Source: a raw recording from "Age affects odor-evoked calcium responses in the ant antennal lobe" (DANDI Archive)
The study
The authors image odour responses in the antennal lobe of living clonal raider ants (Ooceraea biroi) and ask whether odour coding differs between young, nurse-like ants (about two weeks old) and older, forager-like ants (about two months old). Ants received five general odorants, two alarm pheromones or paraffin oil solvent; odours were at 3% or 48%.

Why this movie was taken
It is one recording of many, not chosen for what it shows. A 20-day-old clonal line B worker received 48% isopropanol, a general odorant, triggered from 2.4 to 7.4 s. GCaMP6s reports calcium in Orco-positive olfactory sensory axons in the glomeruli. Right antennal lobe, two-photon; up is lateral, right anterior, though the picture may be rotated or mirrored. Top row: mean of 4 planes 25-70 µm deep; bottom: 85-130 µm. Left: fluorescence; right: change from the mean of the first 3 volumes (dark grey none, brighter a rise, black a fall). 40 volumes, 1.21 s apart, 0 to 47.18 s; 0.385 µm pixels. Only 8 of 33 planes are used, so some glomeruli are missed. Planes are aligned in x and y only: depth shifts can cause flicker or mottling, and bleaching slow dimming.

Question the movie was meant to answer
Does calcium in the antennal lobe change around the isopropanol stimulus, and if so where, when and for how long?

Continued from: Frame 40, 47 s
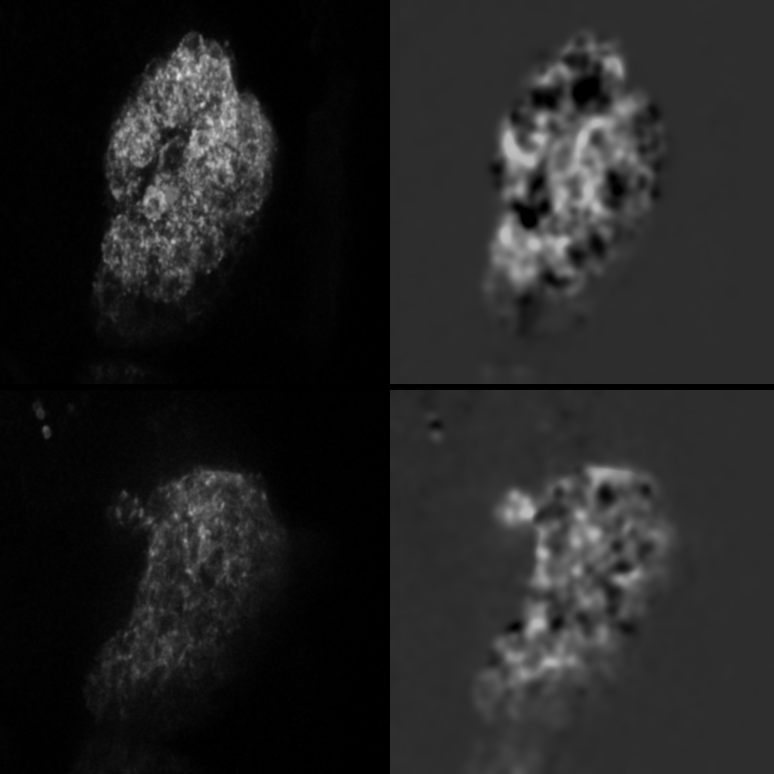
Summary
Orco-positive sensory axons carry odour signals from the antenna to glomeruli, where presynaptic calcium triggers transmitter release onto unlabelled downstream neurons. GCaMP6s shows these terminals at rest at 0 s. Superficial terminals probably began responding at 5 s, about 2.4 s after the trigger, with a mean gain of 16% mixed with movement. Most of the deep neuropil rose at 6 s (75%), and both depths then climbed steeply to a peak at 12-13 s, about 350% above baseline deep and 155% superficially. The deep change map clips there, but the fluorescence hardly does. A small cluster beside the deep lateral neuropil joined late, by 8-10 s, and peaked only at 19-21 s.

Recovery began by about 14 s. The gain halved near 27-28 s. Superficial terminals broke into patches, with the posterior flank holding its gain longest, while deep terminals recovered smoothly and fairly evenly; their mosaic after 35 s is exaggerated by the map's scale. At 47 s mean gain was still 22-25%. Continued firing, lingering odour or slow calcium clearance could each sustain this.

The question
The movie answers this largely. Calcium very probably rises after the isopropanol trigger, from about 5 s, in most of the deep neuropil and much of the superficial lobe. It peaks about 5 s after the trigger ends, is more than halved by 34 s and has not fully gone at 47 s, so its full duration is unknown.

Other recordings help. A second isopropanol recording from this ant has the same onset but a weaker response (about 120% deep, 23% superficial), so timing repeats and strength does not. An alarm-pheromone recording from this ant shows no broad rise, only a slow loss of about a fifth superficially. That resembles the local losses here, so bleaching or drift can explain them and inhibition is not established. Single glomeruli cannot be assigned reliably, because movement, depth shifts and light spread blur them. Without a solvent recording, isopropanol is the likely cause but is not proven.

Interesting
1. The small deep lateral cluster rises after its neighbours, peaks 7 s or more later and keeps about a third of its peak gain at 46 s, when the deep neuropil keeps less than a tenth. It could be a separate glomerular group with slower receptor-neuron firing or calcium clearance, or an axon bundle. I am fairly sure of the time course, unsure of its identity. No comparable rise appears at that place in this ant's weaker isopropanol recording, though its planes may differ. Full-stack anatomy, repeated trials and other odours would test this.

2. Calcium outlasts the trigger by almost 40 s. In flies, the positive responses of these axons fall quickly after a cleanly ended odour in most glomeruli (PMC5960692), but their terminal calcium stays high through sustained odour (PMC6581506), which makes lingering vapour plausible here. Receptor classes may also differ in firing or clearance. I am confident of the persistence, not its cause. Measuring vapour at the antenna, recording receptor neurons and comparing 3% with 48% would separate these.

3. Tissue beyond the medial end brightens and fades with the deep lobe, possibly the opposite antennal lobe responding to odour at both antennae. It does so in this ant's other isopropanol recording too. I am fairly sure of the signal, less of its identity. A wider field of view and stimulation of one antenna would test this.

